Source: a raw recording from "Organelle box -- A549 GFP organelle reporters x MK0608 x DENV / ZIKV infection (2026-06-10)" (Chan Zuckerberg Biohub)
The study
Live human lung adenocarcinoma A549 cells carrying a GFP organelle marker and an mCherry virus reporter are filmed with or without virus, and with MK-0608 (an inhibitor of viral genome replication) or its solvent DMSO. With this marker the conditions are uninfected or dengue, each with MK-0608 (30 uM) or DMSO.

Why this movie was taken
It is one field of the dengue plus DMSO condition (well C1), one of 16; fields of a well may overlap and are not independent replicates. Top left: GFP-SEC61B (endoplasmic reticulum), maximum projection that may miss part of the cell depth. Top right: label-free phase, one plane. Bottom left: mCherry pAL40, a dengue infection sensor; from general knowledge, such sensors are anchored in the endoplasmic reticulum and move into the nucleus once cut by the viral protease. Bottom right: merge, GFP green, mCherry magenta. Spinning-disk confocal, 0.352 µm per pixel, fixed contrast, gamma 0.7; bright parts can saturate. Only four frames, at 0, 6, 12 and 18 h after the first; filming began a few hours after virus was added, dose not given. Cells can move, divide or detach unseen between frames. No bleaching, drift or focus correction.

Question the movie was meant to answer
Do the distributions of the sensor and of SEC61B change over 18 h in dengue-exposed cells without the drug, and if so when and in which cells?

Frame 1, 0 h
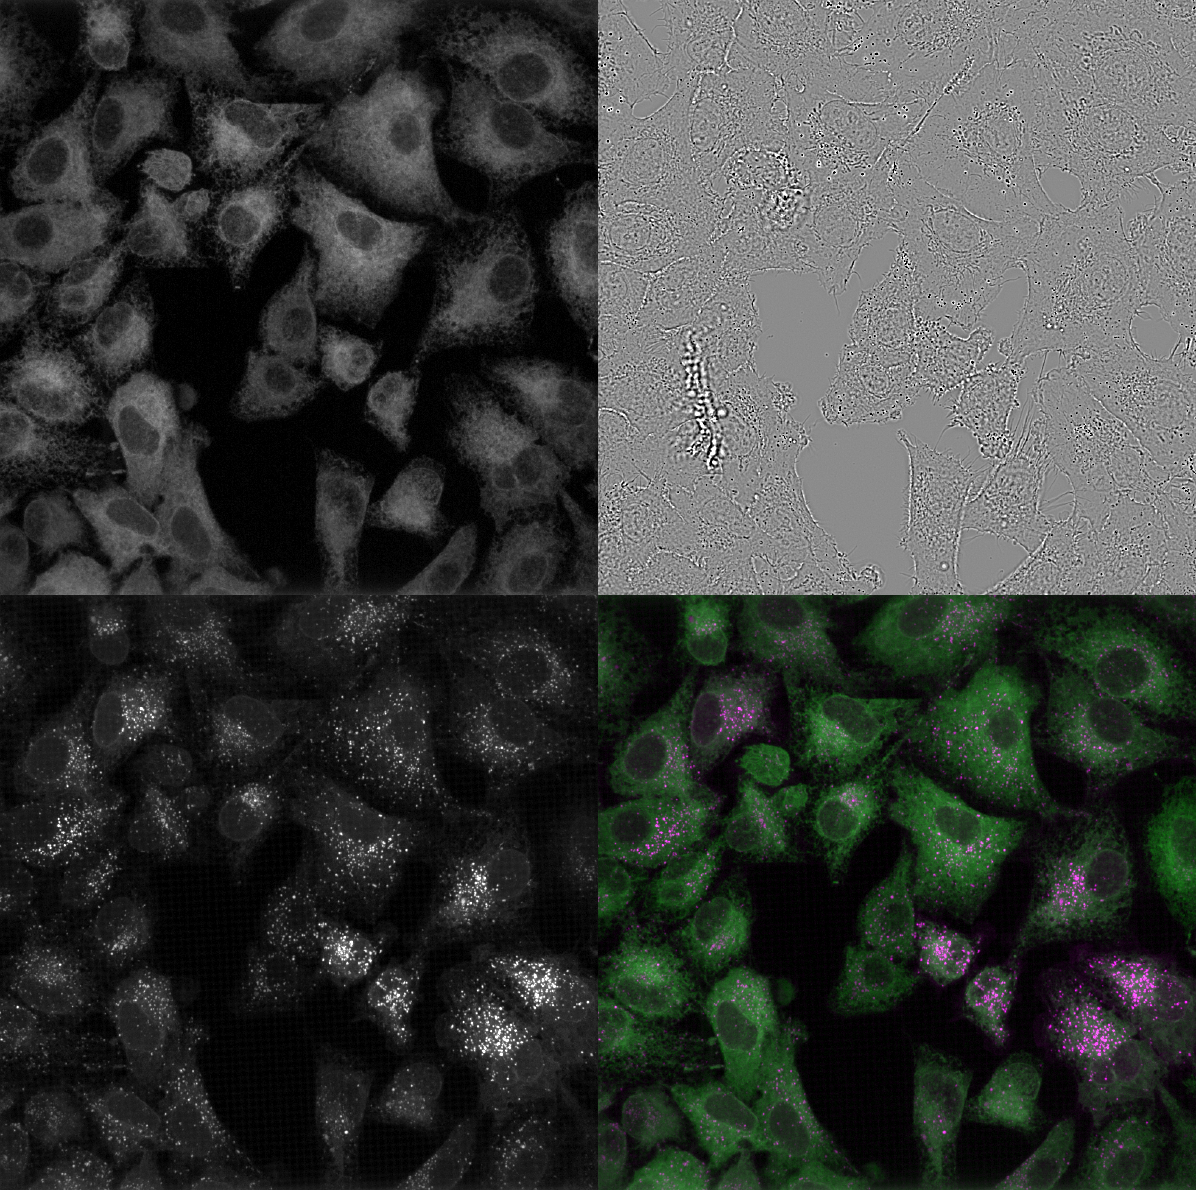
These A549 epithelial cells carry two reporters of the compartment dengue depends on. SEC61B belongs to the translocon, the channel that passes new proteins into or across the ER membrane. From other work, dengue RNA is translated there into one polyprotein, which the viral NS2B-NS3 protease and host proteases cut apart, and the virus then remodels ER membrane into replication compartments. The sensor should stay tethered to the ER until the viral protease frees its mCherry part to enter the nucleus, so it reports protease activity rather than virus entry. With only DMSO present, replication is not blocked.

Most cells are spread and still have an ordinary ER: SEC61B forms a network, dense around the nucleus and thinner toward the edges, with the nuclear envelope outlining a dark nucleus. Sensor faintly marks cytoplasm and nuclear rims, but its brightest signal is in puncta, often clustered beside the nucleus. These are probably lysosomes or autophagic bodies, where mCherry resists degradation, or else aggregates; their abundance varies widely between cells, so brightness alone does not indicate infection. Some nuclei carry a weak sensor haze, but none clearly fills above its cytoplasm. Widespread sensor cleavage is therefore not evident yet, which fits early infection but cannot show which cells the virus has entered.

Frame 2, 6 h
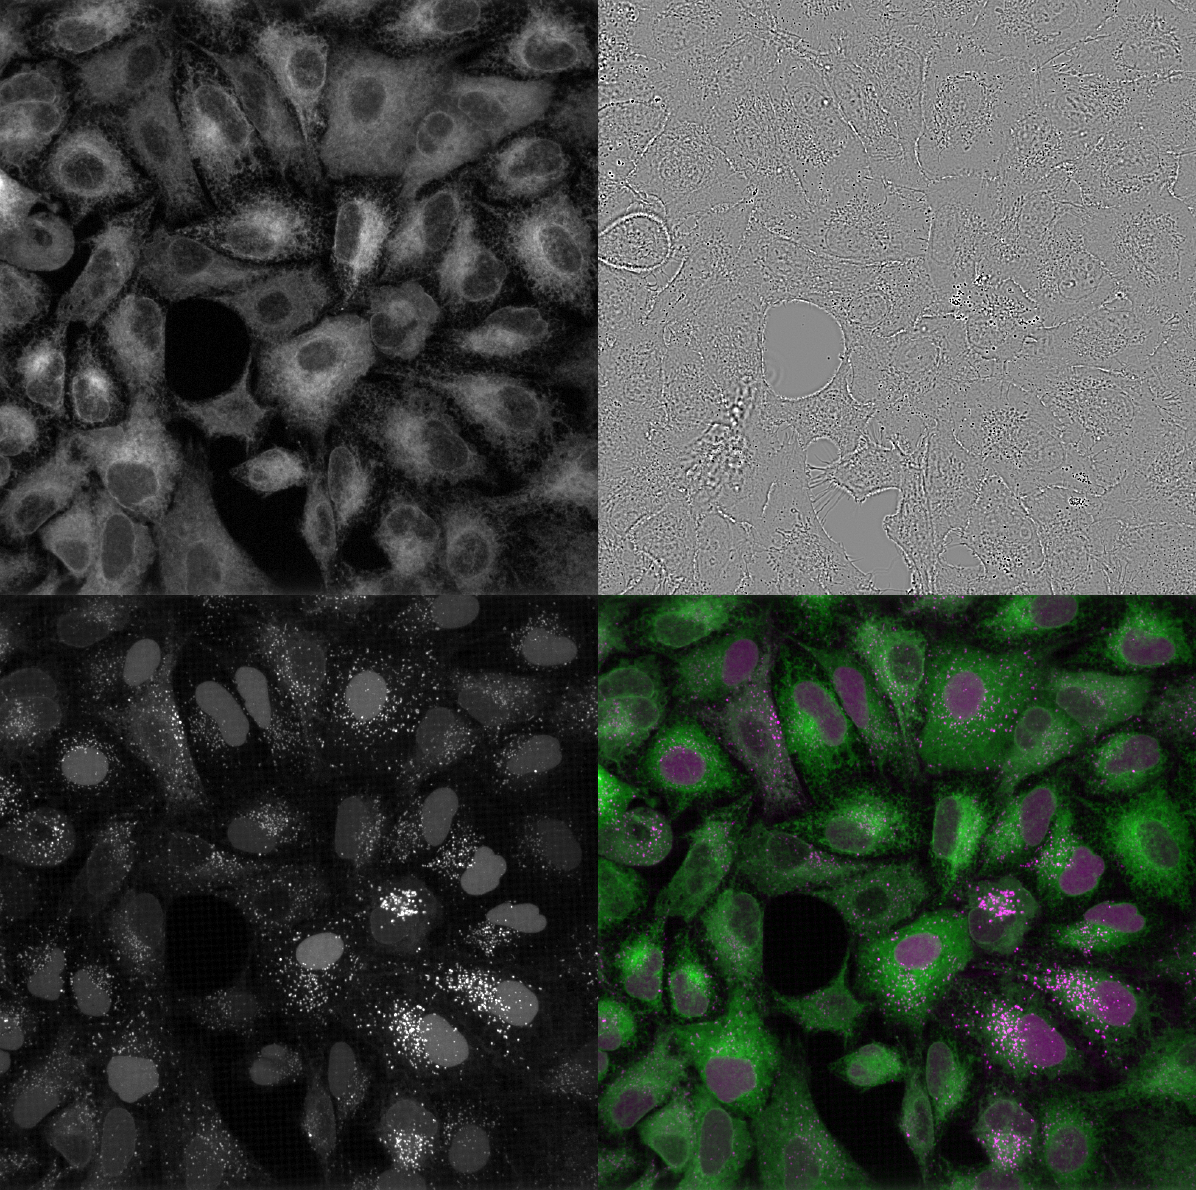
Viral protease has become active in many of these cells: the sensor now fills roughly half the nuclei, often above the surrounding diffuse cytoplasmic signal, where none was clearly filled at 0 h. In the uninfected fields nuclei stay unfilled, which argues against virus-independent release. Incoming virions carry no NS2B-NS3, so viral RNA has been translated, though translation does not prove that the genome has been copied. Freed mCherry probably accumulates, so nuclear brightness reflects past cleavage and sensor supply as well as current protease activity.

Responders are unsynchronised. Strongly filled nuclei sit beside weak or dark ones, probably because cells differ in viral dose, entry time or replication rate. Puncta persist and still do not predict cleavage: two neighbouring puncta-rich cells have filled nuclei, while another nearby has only a weak nuclear signal.

SEC61B is brighter and more concentrated beside the nucleus in many cells, including some with weak nuclear sensor. Early ER remodelling is possible, but thicker cells or higher reporter expression could also explain it. The responding cells remain mostly spread, without obvious widespread death. One rounded cell with a central clearing in both markers is probably in mitosis, so division has not stopped in the population.

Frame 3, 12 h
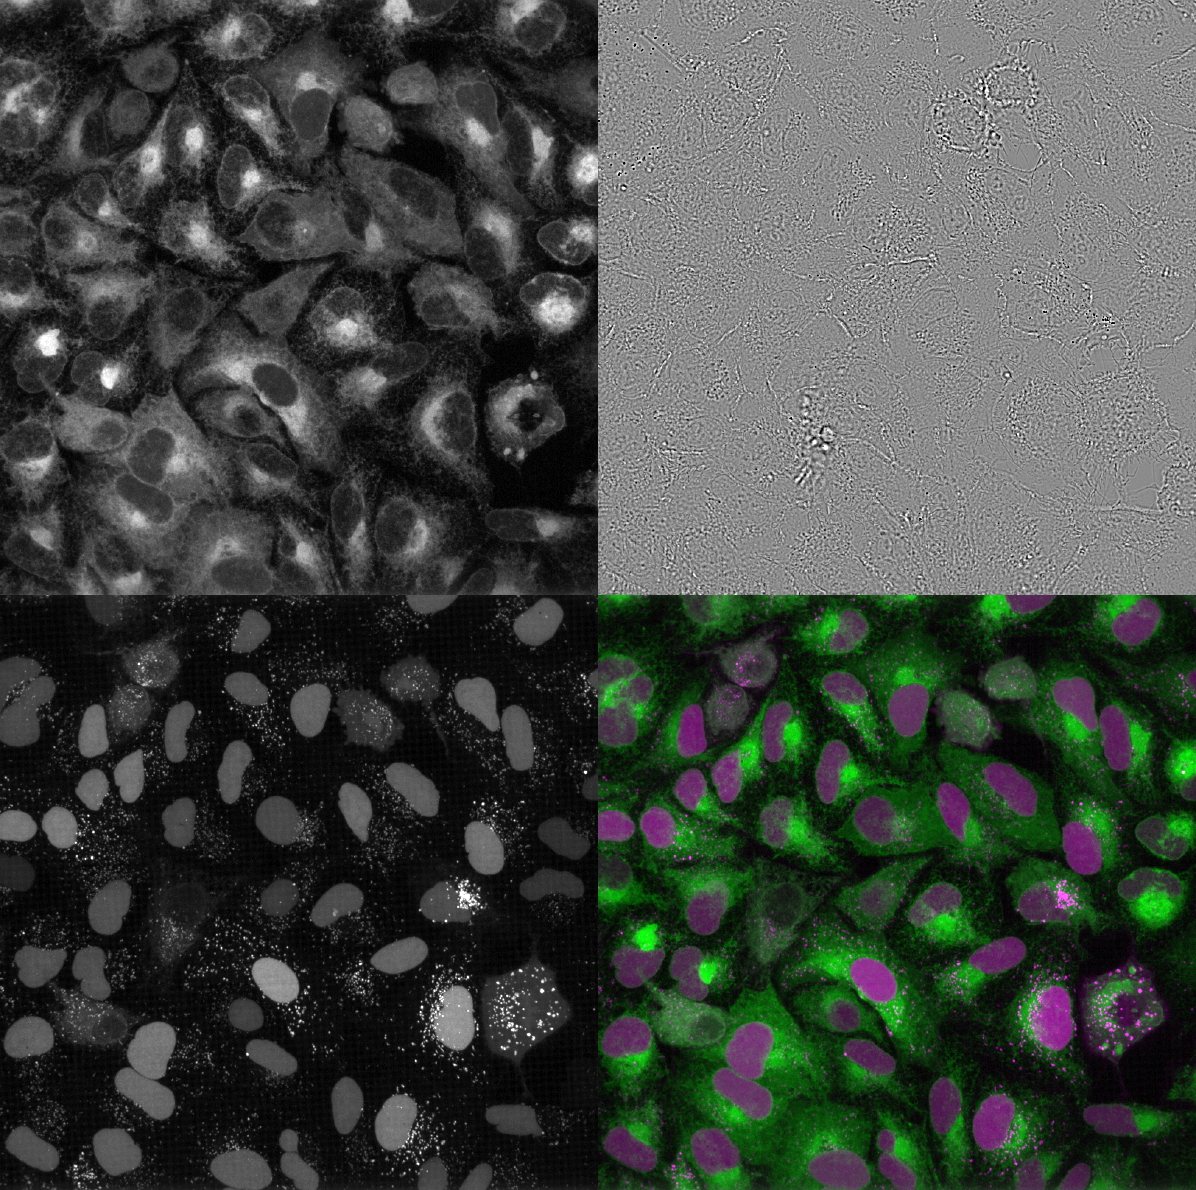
Viral protease has now acted in most cells: the sensor fills roughly 85% of nuclei while the diffuse cytoplasmic signal around many of them has dropped, as expected if the ER-tethered pool is being cut.

The ER is reorganising too. SEC61B gathers into a dense mass beside the nucleus, often in an indentation, and peripheral ER looks sparse in many of these cells. Dengue replication sites concentrate in perinuclear ER in other work [PMC10754076], so this is probably viral remodelling, though SEC61B does not mark viral RNA. Crowding is an unlikely cause, because uninfected fields at least as crowded form few such masses. Some filled nuclei still have dispersed ER, and at 6 h filling was common without compact masses, so cleavage probably becomes detectable first. Along one edge, cells with masses have weaker nuclei that still exceed their cytoplasm; they may simply make little sensor.

Two spread cells clearly keep sensor outside dark nuclei and lack a mass. Two rounded pairs, perhaps recent daughters, carry sensor almost evenly through the cell, one pair slightly brighter at the nucleus, so they are not clear non-responders. A contracted puncta-rich cell is probably in mitosis, perhaps abnormally: SEC61B surrounds a ragged clearing without a visible nuclear envelope, and diffuse sensor fills both clearing and cytoplasm. If its nucleus was already filled, envelope breakdown would have released the freed mCherry. Widespread death is not evident.

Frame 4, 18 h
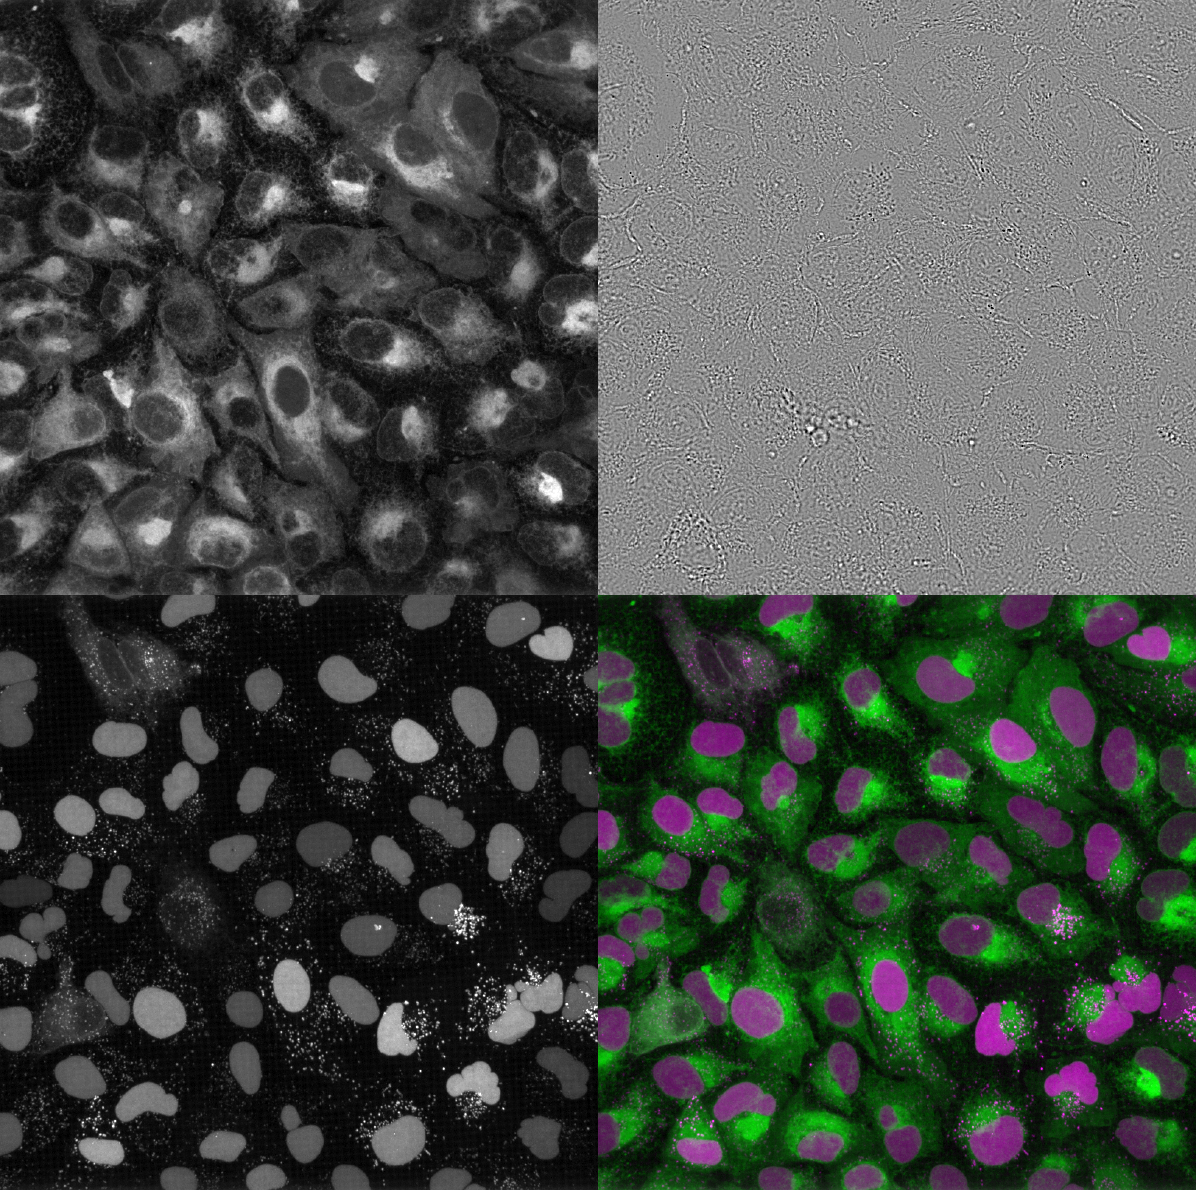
Viral protease activity has now reached nearly every sensor-expressing cell, and filled nuclei have brightened by about a quarter. The few clear exceptions, a touching pair and two single cells, keep diffuse sensor outside dark nuclei and lack a compact SEC61B mass. The single cells probably match excluders from 12 h; the pair may be rounded daughters that have since respread. Where the other rounded pair lay, nuclei are now filled, so its even sensor was perhaps a passing state after division or a delayed start. The persistence of the rest suggests delayed or unproductive infection, perhaps helped by interferon defences, though this is untested.

ER remodelling appears to level off: the number of compact SEC61B masses is nearly the same as at 12 h. Many fit into kidney-shaped or lobed nuclei, and the accumulated membrane may press on the nucleus. However, uninfected and MK-0608-treated cells also include curved or lobed nuclei without such masses, so shape alone does not show viral deformation. Several strongly filled oval nuclei remain surrounded by dispersed ER, so cleavage does not predict the extent of remodelling.

The contracted cell is no longer recognisable. Nearby, puncta-rich cells now have very bright, lobed nuclei; some could be its daughters, with freed mCherry imported again after division, but the six-hour gap prevents tracing. Most cells remain attached and spread, so extensive protease activity precedes any widespread death.

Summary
Dengue RNA is translated at the ER, and the viral protease then cuts the ER-tethered sensor, releasing mCherry into the nucleus. At 0 h, A549 cells kept a spread SEC61B network, and no nucleus clearly filled with sensor. By 6 h about half the nuclei were filled, unevenly between neighbours, while compact SEC61B masses were still uncommon. By 12 h roughly 85% were filled, diffuse cytoplasmic sensor had fallen, and many cells had gathered ER into a dense mass beside the nucleus. By 18 h nearly every sensor-expressing cell was filled and nuclei had brightened further, but the number of masses had levelled off. Cleavage thus became detectable before strong ER reorganisation, probably because replication membranes build up after viral proteins are made. A few cells kept sensor outside the nucleus. Sensor puncta varied widely between cells and did not predict cleavage. Most cells stayed attached, some probably divided, and the gaps between them largely closed, so widespread death was not evident.

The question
Yes, both distributions change. Sensor enters about half the nuclei between 0 and 6 h, most by 12 h and nearly all by 18 h. SEC61B concentrates modestly by 6 h and forms compact perinuclear masses in many cells at 12 and 18 h. Most cells with masses have filled nuclei, whereas clear sensor excluders lack them; some filled cells nevertheless keep dispersed ER. Another field of this well repeats the sequence. In the uninfected fields examined, nuclei do not fill and masses stay rare despite crowding. In two dengue fields with MK-0608, nuclei fill later, more dimly and in fewer cells, and masses are fewer and mostly less compact. Infection therefore probably drives both changes, and replication amplifies them; filling under the drug may reflect translation of incoming genomes or incomplete inhibition. In another dengue reporter line, nuclear signal began about 8 h after infection and correlated with perinuclear ER signal [PMC9640912]. Six-hour gaps prevent exact timing and reliable tracking, and no stain shows viral RNA or protein.

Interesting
Division may temporarily scramble the sensor readout. At 12 h one puncta-rich cell had a ragged SEC61B-free clearing and sensor throughout, as if its nuclear envelope had opened, and two rounded pairs held sensor almost evenly. Confidence in mitosis is moderate for the first cell and low for the pairs; ten-minute imaging with a histone marker, followed by viral RNA staining, would test it.

What gathers the ER to one side is open. In A549 cells with West Nile or Zika virus, replication sites collect at the microtubule-organising centre inside a vimentin cage, requiring microtubules and HDAC6 [PMC13288479]; movement of Zika ER clusters was instead independent of microtubules in another study [PMC10754076]. Nuclear indentation is a poor guide, as control nuclei can also be curved or lobed. Gamma-tubulin and vimentin imaging with microtubule disruption in dengue-infected A549 would separate these.

Puncta dim by 18 h, but individual puncta dim about as much in uninfected fields, so bleaching or another general change is likely. The cell area they cover falls by about a third here and hardly at all without virus, consistent with cleavage diverting sensor from lysosomes, or with altered autophagy. Confidence is low; LAMP1 labelling and a cleavage-resistant sensor would help.

